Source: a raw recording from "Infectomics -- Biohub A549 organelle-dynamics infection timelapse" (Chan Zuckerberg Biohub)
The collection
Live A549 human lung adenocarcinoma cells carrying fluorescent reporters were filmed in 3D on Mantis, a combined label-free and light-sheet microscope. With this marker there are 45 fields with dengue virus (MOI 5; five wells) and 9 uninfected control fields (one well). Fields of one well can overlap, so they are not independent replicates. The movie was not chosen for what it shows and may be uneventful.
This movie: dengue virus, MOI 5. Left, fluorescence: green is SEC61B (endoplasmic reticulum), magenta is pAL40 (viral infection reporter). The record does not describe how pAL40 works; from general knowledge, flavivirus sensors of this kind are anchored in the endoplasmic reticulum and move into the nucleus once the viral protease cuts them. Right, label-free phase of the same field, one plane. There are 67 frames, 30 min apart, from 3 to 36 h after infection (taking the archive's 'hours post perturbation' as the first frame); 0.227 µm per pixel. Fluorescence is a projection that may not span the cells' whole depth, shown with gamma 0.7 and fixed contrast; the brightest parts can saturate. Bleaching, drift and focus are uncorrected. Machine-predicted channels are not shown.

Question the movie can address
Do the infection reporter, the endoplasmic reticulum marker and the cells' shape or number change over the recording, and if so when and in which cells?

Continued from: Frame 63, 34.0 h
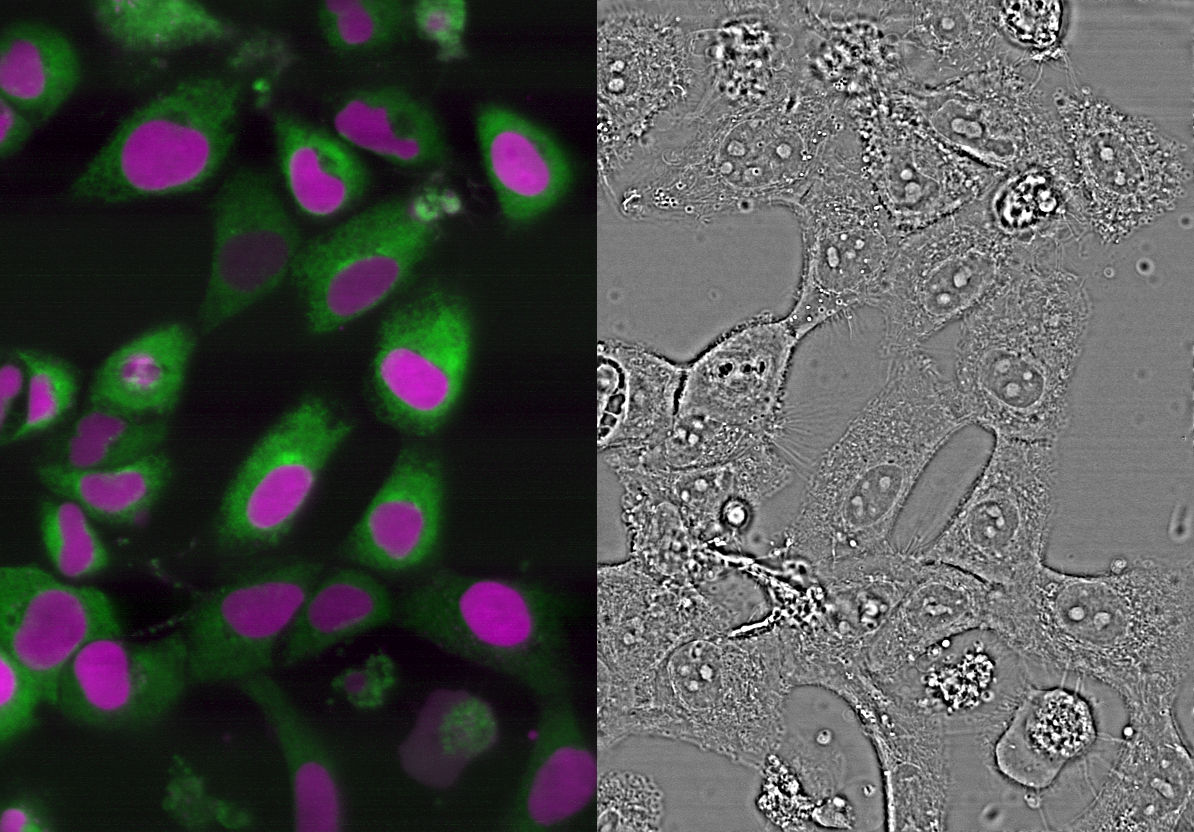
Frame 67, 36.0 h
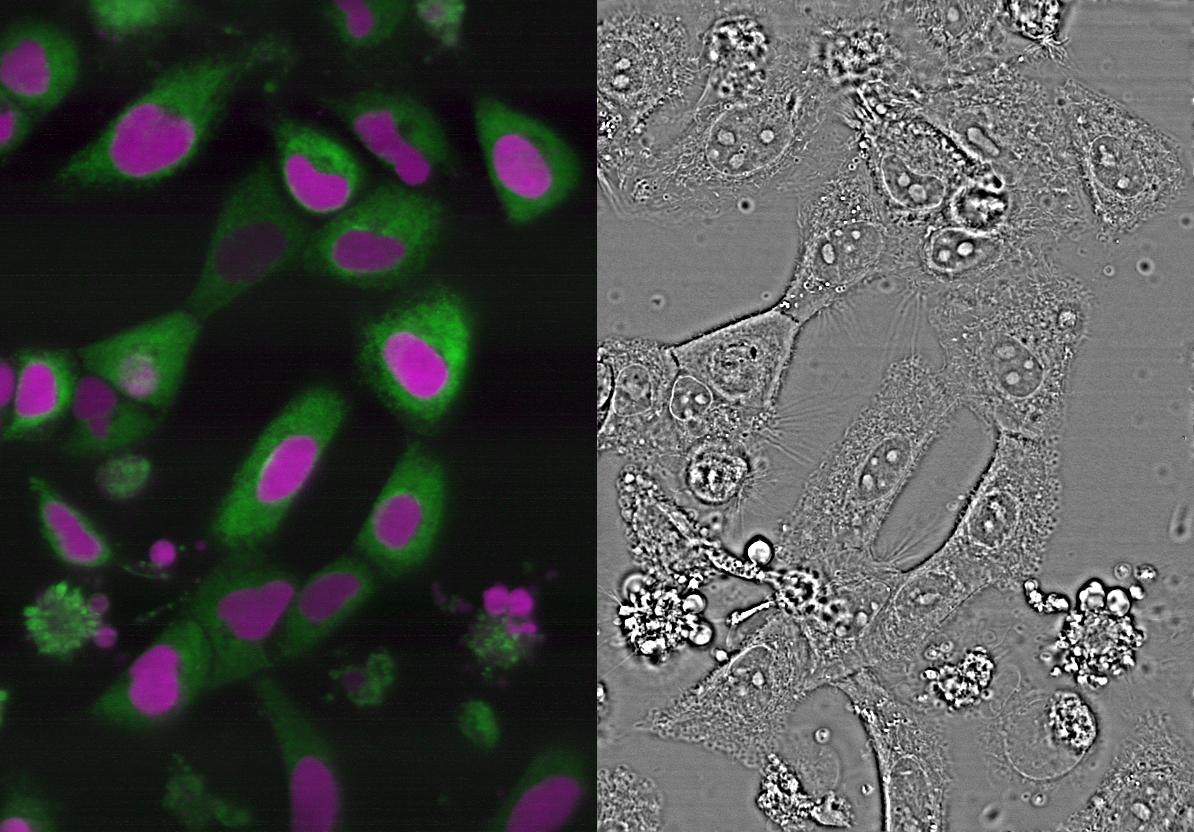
Death dominates the final two hours, and it takes at least two forms. Two reporter-bright cells fragment much like the earlier apoptotic ones: the large lower-left cell by 34.5 h and the large cell at lower right by 35.5 h, whose compact pAL40-positive nucleus then breaks into several round bodies. One daughter of the slender cell, born about 3 h before, instead shrinks by 34.5 h to a smooth, rounded body with little pAL40, perhaps through membrane leakage; its sister stays attached with a bright nucleus. The swollen lower-right cell keeps its reporter until 35.5 h, then loses it by 36.0 h, leaving only a faint outline and contracted ER. This supports membrane rupture over failed mitosis.

The patchy-nucleus cell neither rounds nor divides, and its dim nucleus becomes more even, so normal mitosis now looks unlikely; stress or exit without division is possible.

The faintest nucleus survives and keeps fading, to about a third of its level at 17 h. Its cell has almost no reporter left to cut, so its dimness cannot show whether it is infected. Most survivors remain reporter-bright with spread ER, so nuclear pAL40 precedes many deaths but does not set when they occur.

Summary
Dengue translates and replicates on the ER. If pAL40 is an ER-anchored sensor like a published one (PMC9640912), viral protease should free it to enter nuclei. At 3 h pAL40 lay in cytoplasm and puncta, with nuclei about half as bright. It rose in a slender cell's nucleus from about 5.5 h, was strong in many cells by 13 h and bright in most by 17 h, while cytoplasmic reporter faded. Timing varied: a dim-nucleus mother divided by 15.5 h and her daughters switched between 17.5 and 22 h. Two other cells kept dim nuclei but had almost no cytoplasmic reporter, so they probably held little sensor, mostly cut. In one of them the nucleus faded until 36 h.

Cells kept dividing, often with reporter-positive nuclei. Mitoses were frequent from 3.5 to 19 h, then sparse: one at the left edge at 23 h, and the slender cell itself at 31.5 h. The first death came at 24.0 h, another at 26.0 h, and four more by 29.5 h; about eleven cells had died by 36 h. Most fragmented as in apoptosis, and one swelled and apparently ruptured. SEC61B-marked ER stayed spread in most survivors, reorganising around mitosis and contracting in dying cells.

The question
Largely answered for the reporter. The typical nuclear-to-cytoplasmic ratio of pAL40 rises from about 0.4 at 3 h to 0.9 at 9 h and above 3 from 15 h. It stays below about 0.5 in two fields of the one uninfected well, so imaging time alone does not cause the switch. A field from another infected well switches over the same hours. Intact cells rise from roughly 20 at 3 h to about 32 at 17 h, then fall to about 22 at 36 h; these counts are approximate because cells also cross the field edge. The uninfected fields show no comparable late wave of fragmentation, and one examined closely still has dividing cells at 32 h. Shape changes come mainly from mitosis, respreading and, from 24 h, death. The ER shows no general collapse, only local, sometimes reversible concentration. Deaths therefore accompany infection here, but a single control well and no direct viral or protease readout leave their cause, and cleavage itself, unproven.

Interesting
1. Both daughters of the dim-nucleus mother switched late (17.5–22 h), whereas the earliest-switching slender cell lived about 24 h before dividing and losing one daughter at 34.5 h. Sisters may inherit a viral load or antiviral state. The shared delay is fairly clear in this one pair, its cause unknown. Lineage tracking across wells, with viral RNA or NS3 staining at the end, would test whether sisters match better than neighbours and whether early switching predicts death.

2. The top-edge cell gathered SEC61B beside its nucleus (21.5–24 h), loosened it by 26.5 h, concentrated it again by 29.5 h and died by 30.5 h. This could be ER stress or replication-linked remodelling. The sequence is clear, but its link to death is weak, since cells with dim nuclei also had small spots. Stain for double-stranded RNA and stress markers, and score patches against survival.

3. One reporter-bright cell spilled pAL40 beyond its contracted ER (31.5 h), swelled, then lost it by 36 h, unlike its blebbing neighbours. I am moderately confident this was lytic. A membrane-impermeant dye, a caspase sensor and inhibitors of caspases, RIPK1 or gasdermin D would separate the pathways.

